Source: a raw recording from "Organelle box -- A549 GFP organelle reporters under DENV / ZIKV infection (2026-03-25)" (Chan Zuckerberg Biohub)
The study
Live A549 human lung adenocarcinoma cells, each well carrying one GFP-tagged organelle marker, were imaged in 3D every 6 h on a spinning-disk confocal, in two uninfected wells, a Dengue-virus well and a Zika-virus well.

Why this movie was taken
It is one of nine SLC3A2 fields from the Zika well (D4), part of a collection for comparing organelles and cell shape across infection conditions; it was not chosen for any event. Left: GFP-tagged SLC3A2, a plasma membrane marker, as a maximum projection that may not span the cells' whole depth (gamma 0.7, fixed contrast; the brightest parts can saturate). Right: label-free phase reconstructed from brightfield, one plane. No channel reports which cells are infected. Four frames, at 0, 6, 12 and 18 h after the first; filming began a few hours after virus was added, exact delay and dose not given. 0.353 µm per pixel, each panel about 210 µm wide. Cells can move, divide or detach unseen between frames. Bleaching, drift and focus are uncorrected. Fields of one well may overlap and are not independent replicates.

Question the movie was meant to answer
In a well given Zika virus, do the SLC3A2 signal, cell shape, cell number or phase texture change over 18 h, and how does this compare with uninfected and Dengue wells?

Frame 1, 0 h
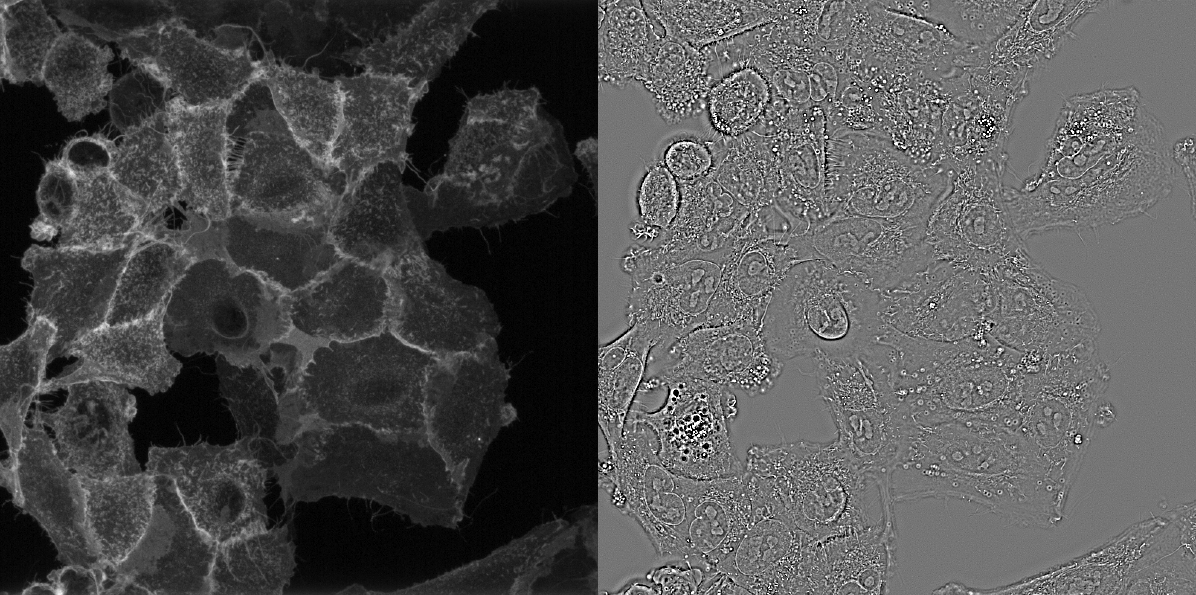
These A549 cells display GFP-tagged SLC3A2 (CD98hc), a single-pass glycoprotein that carries amino-acid transporters such as LAT1 to the plasma membrane and also binds β-integrins. The tag therefore outlines each cell's surface and folds. Zika virus enters by endocytosis and, in other work, remodels the ER into replication sites. SLC3A2 could respond only indirectly, through altered secretion, endocytosis, adhesion or cell death. The movie asks whether that happens over 18 h.

At this point, a few hours after virus was added, most cells are spread and joined in an epithelial island with open gaps; cells cover about 77% of the view. SLC3A2 is strongest at contacts, where two membranes stand side by side, and dots the surface in short specks, probably microvilli and ruffles. Fine protrusions bridge some neighbours and fringe free edges. Brightness varies from cell to cell, probably through expression or height. In phase, most nuclei have clear nucleoli.

A few cells differ. Small rounded cells at the island's edge could be dividing, detaching or loosely attached. In one very flat central cell the nucleus stands out as a ringed, refractile oval with nucleoli inside; it probably bulges above the thin cytoplasm and lifts the membrane around it. Another cell is packed with vesicles or droplets. A nearly separate patch, probably two overlapping cells, touches the island only through a thin lamella and fibres, and carries bright SLC3A2 patches and vesicles. Without an infection marker, none of these can be attributed to Zika, and such features also occur in uninfected cultures.

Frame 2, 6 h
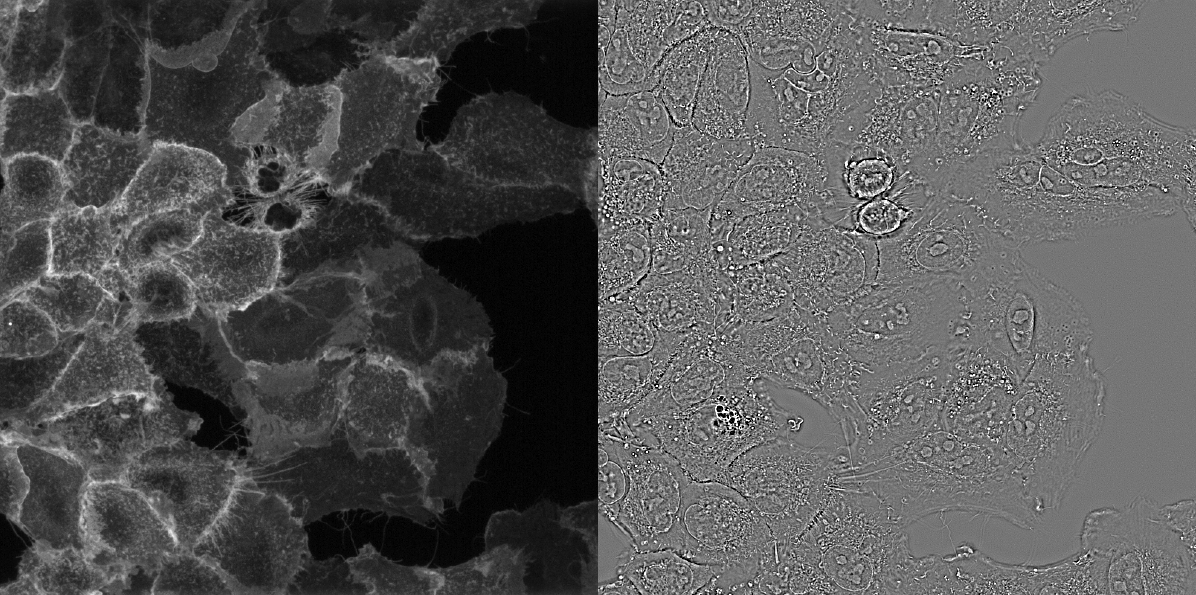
The A549 sheet closes gaps and crowds together rather than breaking down. Cells now cover about 85% of the view, up from 77%: they have filled the open ground behind the island, and the central gap has shrunk to roughly a quarter of its area, by spreading, migration, division or a mix of these. The nearly separate patch is now broadly joined to the island and resolves into two cells, the lower with two abutting nuclei; its bright SLC3A2 patches are no longer evident. Smooth brighter patches where thin cell margins meet are probably overlapping lamellae, which stack extra membrane.

Within the island, two small, round, refractile cells sit side by side, tethered by many SLC3A2-lined fibres. They are probably daughters of a recent division, still held by retraction fibres, along which daughters respread in other cultured cells [PMC7614879]. Two dying or detaching cells remain possible. Their dark centres probably mean the projection misses their tops.

The earlier rounded edge cells can no longer be identified, so their fates are unknown. A flat cell near the open edge now shows a ringed oval nucleus like the one seen before, so this looks like a trait of thin cells. A droplet-rich cell persists nearby with a smaller cluster, perhaps the same one. SLC3A2 still marks contacts and surface specks, with no widespread internalization or cell loss; this neither shows nor excludes infection.

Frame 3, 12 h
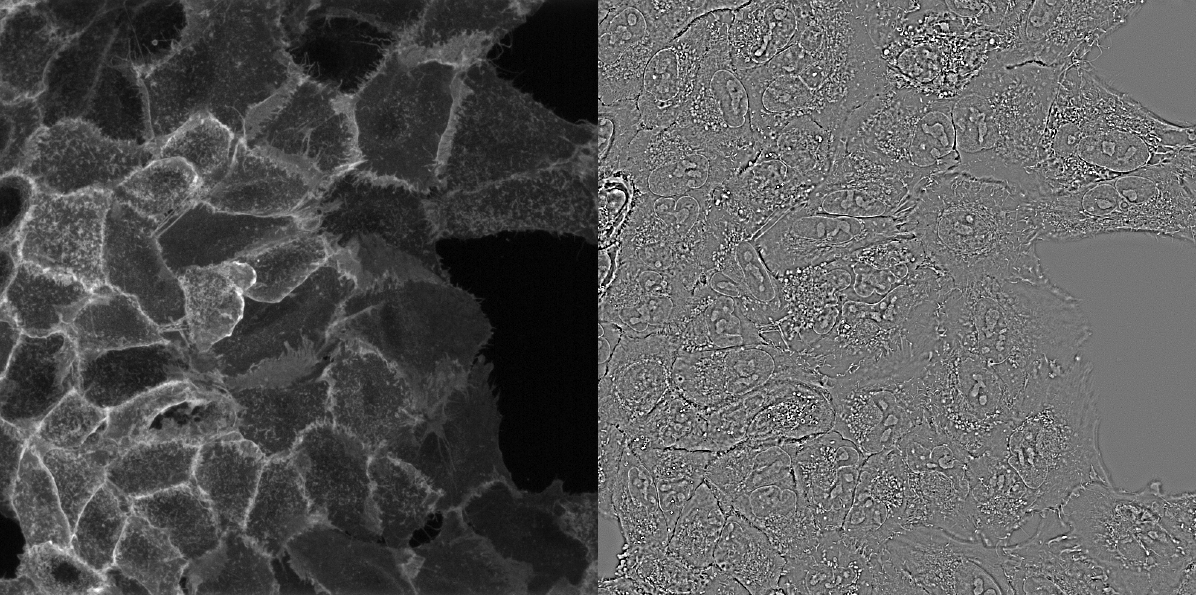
The A549 sheet keeps sealing and packing, with cover reaching about 90%. The central gap has closed and the lower one is nearly gone, and the lower cells now meet along straighter, SLC3A2-rich contacts as smaller polygons. A broad lamella with a fringed front overlaps its neighbour near the closed gap, so spreading probably contributes, alongside division or migration. The large open edge remains but has lost about a fifth of its area.

The rounded pair is gone. Flattened cells occupy its site, which favours daughters that respread, though six unseen hours leave identity unproven. Other raised, refractile cells sit within the crowded part of the sheet, cut by the border of the view, either mitotic or loosening. A bright, lobed cell, packed with granules, seems to ride over its neighbours. The ragged dark centre of another raised cell probably means its top lies above the projection, since phase shows granular cytoplasm there.

One cell stands apart: its cytoplasm has filled with coarse granules while its SLC3A2 signal, already low in the cell at that place 6 h earlier, has roughly halved. Its neighbours keep theirs, so bleaching is unlikely. Failing surface delivery, damage, an early stage of death or a change in height are possible; the virus is only one candidate cause. Several other cells look moderately granular around the nucleus. Zika causes vacuolation in other cell types [PMC7508361], but metabolism, stress or focus could do this too. SLC3A2 otherwise remains at surfaces, with no widespread cell loss.

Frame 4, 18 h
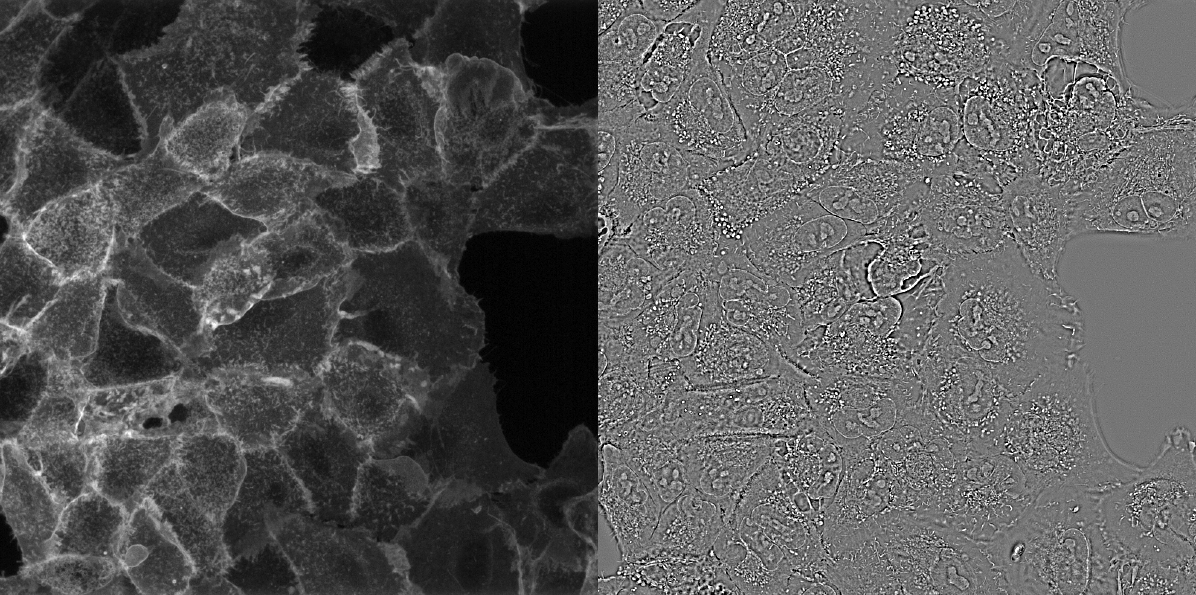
The A549 sheet stays cohesive and keeps rearranging, but net sealing has slowed: cover gains only one or two percentage points, to about 91%. The large open edge narrows slightly, while the fringed central lamella is no longer distinct, probably because its owner retracted or settled into a contact. The bright, lobed cell still sits over its neighbours, now elongated and folded, so it has not simply been shed; crawling and failing attachment both remain possible. Where the raised cell had a ragged dark centre, SLC3A2 ridges now form a meshwork around two small, smooth-rimmed holes. Their interior stays well above the signal of cell-free ground and phase shows cell material there, so they are probably raised tops lying beyond the projection, or breaks in an upper layer over another cell, rather than openings to bare substrate.

Perinuclear granules are clearly more numerous now, with about a third more strong granules per cell area than at 12 h. The dim, granule-filled cell is still in place, its SLC3A2 down by a further third while the sheet's overall signal holds steady; it is failing or changing on its own rather than with its neighbours. Near the upper gap cells look heaped, with large clear rounded bodies, perhaps vacuoles or overlapping folds. Vesicle or lipid accumulation is plausible, but infection, crowding and focus cannot be separated here. Elsewhere SLC3A2 remains surface-associated without widespread cell loss, so any Zika effect needs comparison with the other wells.

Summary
SLC3A2 carries amino-acid transporters to the A549 cell surface and binds integrins, so its GFP tag outlines contacts, folds and protrusions. At 0 h the cells form an epithelial island with open gaps. By 6 h they crowd together, and two rounded cells tethered by retraction fibres are probably daughters of a recent division. By 12 h flattened cells occupy that site, the central gap has closed, and lower cells meet as smaller polygons. A broad, fringed lamella near the closed gap suggests that spreading contributes, with division and migration also likely. By 18 h sealing has slowed: cover runs about 77, 85, 90 and 91%. The sheet still rearranges, some cells ride over or heap against neighbours, and perinuclear granules are clearly more numerous. SLC3A2 stays mainly at the surface, but one cell fills with coarse granules while its SLC3A2 fades from 6 to 18 h. The well received Zika virus, which in other work remodels the ER, but infection of individual cells, and its effect on them, cannot be seen here.

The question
This movie answers the question partly. Cell shape and packing change: gaps narrow, mostly from 0 to 12 h, and small polygonal cells appear at 12 h. Cell number probably rises too, but cells enter and leave the field and were not counted. SLC3A2 keeps its surface pattern, and mean signal per covered area rises about 15% rather than falling. Three uninfected fields also fill in (54 to 90, 38 to 76 and 59 to 95% cover), with SLC3A2 up 2 to 20%, so neither change is distinctive of the Zika well. Strong phase granules per cell area dip at 6 h, return to the starting level at 12 h and rise about 40% above it at 18 h. Those three uninfected fields show no such rise, but neither does a second Zika field, while a Dengue field does, with one cell breaking up; focus may contribute. This field shows no widespread rounding, detachment or lysis by 18 h. With so few fields, two of them from the same Zika well, and no infection marker, no change can be assigned to Zika.

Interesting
1. Granules gather around nuclei in many spread cells, most clearly at 18 h. They could be lipid droplets, lysosomes or virus-related vacuoles. I am fairly sure they increase in this field, but unsure of identity and cause. Neutral-lipid and LAMP1 staining with viral NS3 or dsRNA, in all wells, would separate these.

2. One cell becomes densely granular at 12 and 18 h while its SLC3A2 falls to roughly a third of its 6 h level and its neighbours stay bright. No cell in the other fields compared combined such dim SLC3A2 with such dense granules. It could be infected, stressed, dying for other reasons, or partly out of the projection; that it is one cell throughout is likely, not proven. Viral NS3 or dsRNA staining with a death dye, full z-stacks and faster imaging would test it.

3. At the site of the ragged dark centre at 12 h, SLC3A2 surrounds two smooth-rimmed holes at 18 h. Their signal stays above that of cell-free ground and phase shows cell material there, so bare openings are unlikely. Membrane above the projected planes, large vacuoles, or breaks in an upper layer remain. Confidence is low, including that it is the same cell. Individual z-slices and a cytoplasmic dye would decide.

